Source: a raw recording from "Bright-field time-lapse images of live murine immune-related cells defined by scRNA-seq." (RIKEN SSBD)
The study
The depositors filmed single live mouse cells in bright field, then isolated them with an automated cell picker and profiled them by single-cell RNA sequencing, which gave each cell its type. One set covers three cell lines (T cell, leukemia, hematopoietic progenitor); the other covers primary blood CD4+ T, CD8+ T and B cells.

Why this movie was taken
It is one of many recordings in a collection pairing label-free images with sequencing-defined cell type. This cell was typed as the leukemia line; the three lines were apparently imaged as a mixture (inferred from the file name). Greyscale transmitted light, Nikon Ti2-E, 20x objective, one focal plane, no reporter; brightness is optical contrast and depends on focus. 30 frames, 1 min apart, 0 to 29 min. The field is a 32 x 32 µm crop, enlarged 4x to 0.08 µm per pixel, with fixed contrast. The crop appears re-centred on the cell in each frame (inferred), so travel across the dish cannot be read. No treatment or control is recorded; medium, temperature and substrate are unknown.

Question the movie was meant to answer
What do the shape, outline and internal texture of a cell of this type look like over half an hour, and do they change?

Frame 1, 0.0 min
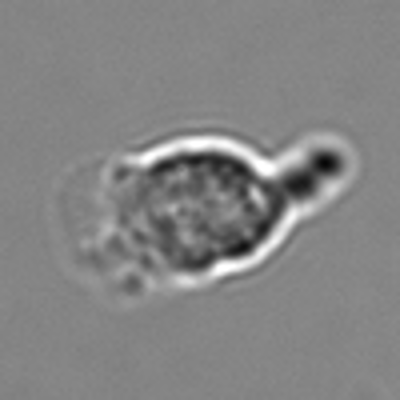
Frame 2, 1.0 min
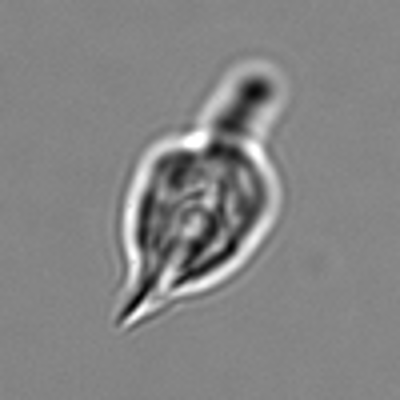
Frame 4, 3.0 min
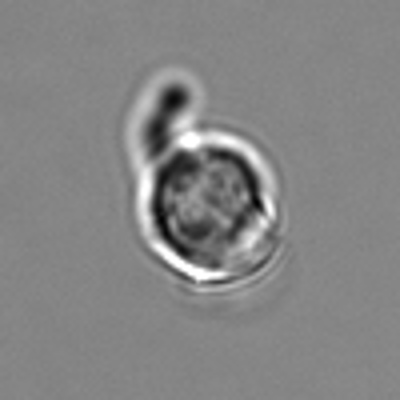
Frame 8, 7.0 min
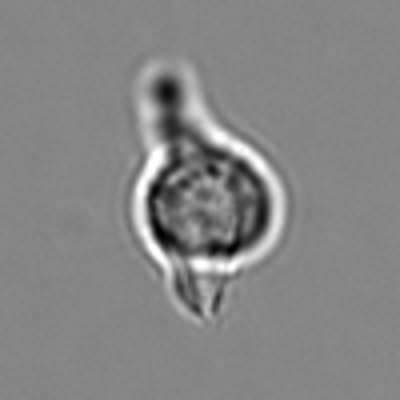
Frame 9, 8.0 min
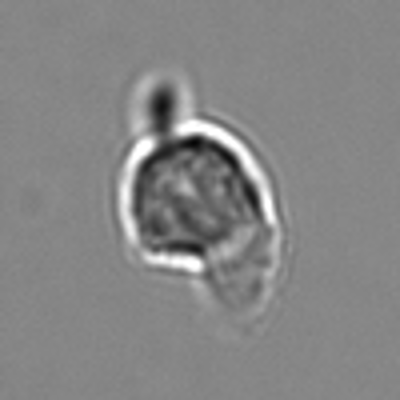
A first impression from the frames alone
Successive fronts creep round the cell in one rotational sense, then jump back. Seen, by eye and in the displayed orientation: the main protrusion moves anticlockwise from 0 to 3 min. It appears further back at 7 min, then advances almost steadily until 13 min. It is replaced by a site far behind at 12-14 min, advances again through 15-19 min, drops back at 20-24 min, advances through 26-28 min, and jumps back at 29 min. Individual sweeps cover up to roughly 120-130 degrees. The tail turns far less within a sweep; between 7 and 13 min it turns slightly the other way, so whole-cell rotation does not explain that sweep. The notes treat each turn singly and miss this sawtooth. Inference: a laterally travelling actin-assembly zone, with refractory cortex behind it, or a chiral turning bias could produce it. An elastic tail tether could supply the resets. A directional turning bias has been described in other polarised leukocyte-like cells. With about four sweeps in one cell, chance is not excluded, and true handedness depends on whether the image is mirrored.

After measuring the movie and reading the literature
Creeping cell fronts: weak, unrepeated one-way evidence
In one of two similar tail-bearing mouse leukaemia cells the main bulge shifted anticlockwise three times and then dropped back, but the one-way sense is not clearly beyond chance and the second cell did not show it.

The test that would settle this, an actin reporter filmed every few seconds in many cells, cannot be run here. What follows comes from two tail-bearing leukaemia cells filmed in bright field once a minute, plus two weak untailed comparisons.

The cell keeps a knobbed tail and throws out lobes on its opposite half. I segmented each outline and measured lobe and tail bearings. Three anticlockwise shifts are real: about 90 degrees at 7-12 minutes, with the tail turning 21 degrees the other way; 126 degrees at 13-19 minutes; and 84 degrees at 21-25 minutes, both with little tail movement. The reader's first sweep is the whole cell turning (tail 121, lobe 105 degrees), and the 26-28 minute sweep is 18 degrees against 15 for the tail. The large reset at 12-13 minutes is one lobe replacing another: the old one continues forward while a second grows behind it.

Is there one rotational sense? Relative to the tail, 16 steps are anticlockwise and 13 clockwise, and successive steps alternate more than they repeat. Tail-frame asymmetry tests are not significant once step signs are randomised, and a profile cross-correlation that detects a synthetic sawtooth finds nothing significant. Against this, shuffling gave p<0.001, and laboratory-frame skew is marginal to significant in several settings, even without the first four minutes or the largest step. The settings overlap and are unadjusted. Power is good for a clean sawtooth but only 0.41 with 30 degrees of jitter, so a noisy one is not excluded.

The matched cell, plate12_60, has a similar tail and a more widely wandering front, yet no sawtooth: 0 of 1. The two untailed cells show no significant bias.

I judge ordinary lobe turnover, confined opposite the tail, most likely (about 65%). That successive bearings are separate short-lived protrusions is inference from other cells. A travelling actin zone, chirality and an elastic tether are untested as mechanisms. Minute sampling could join separate lobes into an apparent sweep; the body-centre choice alters the skew; projection and mirroring hide true handedness; re-centring hides travel and tether recoil. The movie shows all 30 frames, unaveraged, so frame selection is not a cause.

The record has no paper. The nearest opened work, PMC3305346, reports laterally shifting protrusion in Dictyostelium. Only a repeated one-way sweep with resets would be new, and it is not established.

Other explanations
(1) Whole-cell turning: accounts for 0-4 min (tail +121, tip +105); not 7-12 min (tail -21); minor in 13-19 and 21-25 min.
(2) Laterally travelling actin-rich zone within single sweeps, no fixed handedness: in 1 of 3 sweeps (10-13 min) a pointed arm looks continuous at 330, 339, 357, about 41 deg. No actin readout, 1-min sampling. About 20%.
(3) Chiral or one-way bias: marginal in the main cell, absent in 1 of 1 matched cell; mirroring unknown. About 8%.
(4) Elastic tether causing resets: at 12-13 min the old lobe continues forward while another grows behind, which does not look like recoil; tip and tail steps uncorrelated (rho 0.27, p 0.16). One reset examined closely; force not measurable in a re-centred crop.
(5) Centre and projection artefact: changing the centre moves the tail-frame skew from -1.2 to 0.0, so part of the sawtooth could be produced by the cell bending under a moving centre. About 7% as sole cause.

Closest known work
Nearest, PMC3305346 (passages opened): in Dictyostelium, protrusive activity shifts along the leading edge (at least 21 um/min for about 20 s), and curvature waves run backward on roughly alternating sides, sometimes several on one side. Same: lateral shift of protrusion in an amoeboid cell. Differs: organism, seconds-scale sampling, no one-way sawtooth. What would be left as new is a repeated one-way sweep with resets in a tailed leukaemia cell, which is not established here.
PMC2668753 (passages opened): split pseudopods about 55-60 deg apart, alternating about 3:1, interrupted by near-random de novo ones. Resembles the lobe replacement; differs in organism and time scale.
PMC3310873 (passages opened): excitable cortex with memory, zig-zag pseudopods.
PMC6705860 (passages opened): microglial peripheral ruffles set turns; cites Dobereiner 2006 lateral membrane waves (not opened).
PMC10553818 (passages opened): HL-60 cells with local negative feedback at the front; can be driven to turn either way.
PMC10332813 (review passages opened): lateral edge waves in several cells, Hem-1 waves in neutrophils, actin waves in T cells.
PMC7725310 (passages opened): pseudopod timing.
The leukocyte turning-bias work the reader alludes to was not found; only a lead.

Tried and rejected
Skew against shuffle and Gaussian AR(1) (p<0.001) is not taken as proof of repeated sweeps: in the tail frame it depends on one step and on the centre, and fails the sign-flip null. The lab-frame shuffle of step signs (p 0.00) includes the whole-cell turn and tail drift of +108 deg. Lab-frame skew without 0-4 min remains marginal to significant in some settings and is not dismissed, but is unadjusted for many settings. A first robustness run returned nothing. No edge-velocity kymograph was made: re-centring and 1-min gaps make edge points hard to follow; radial-profile cross-correlation replaced it.

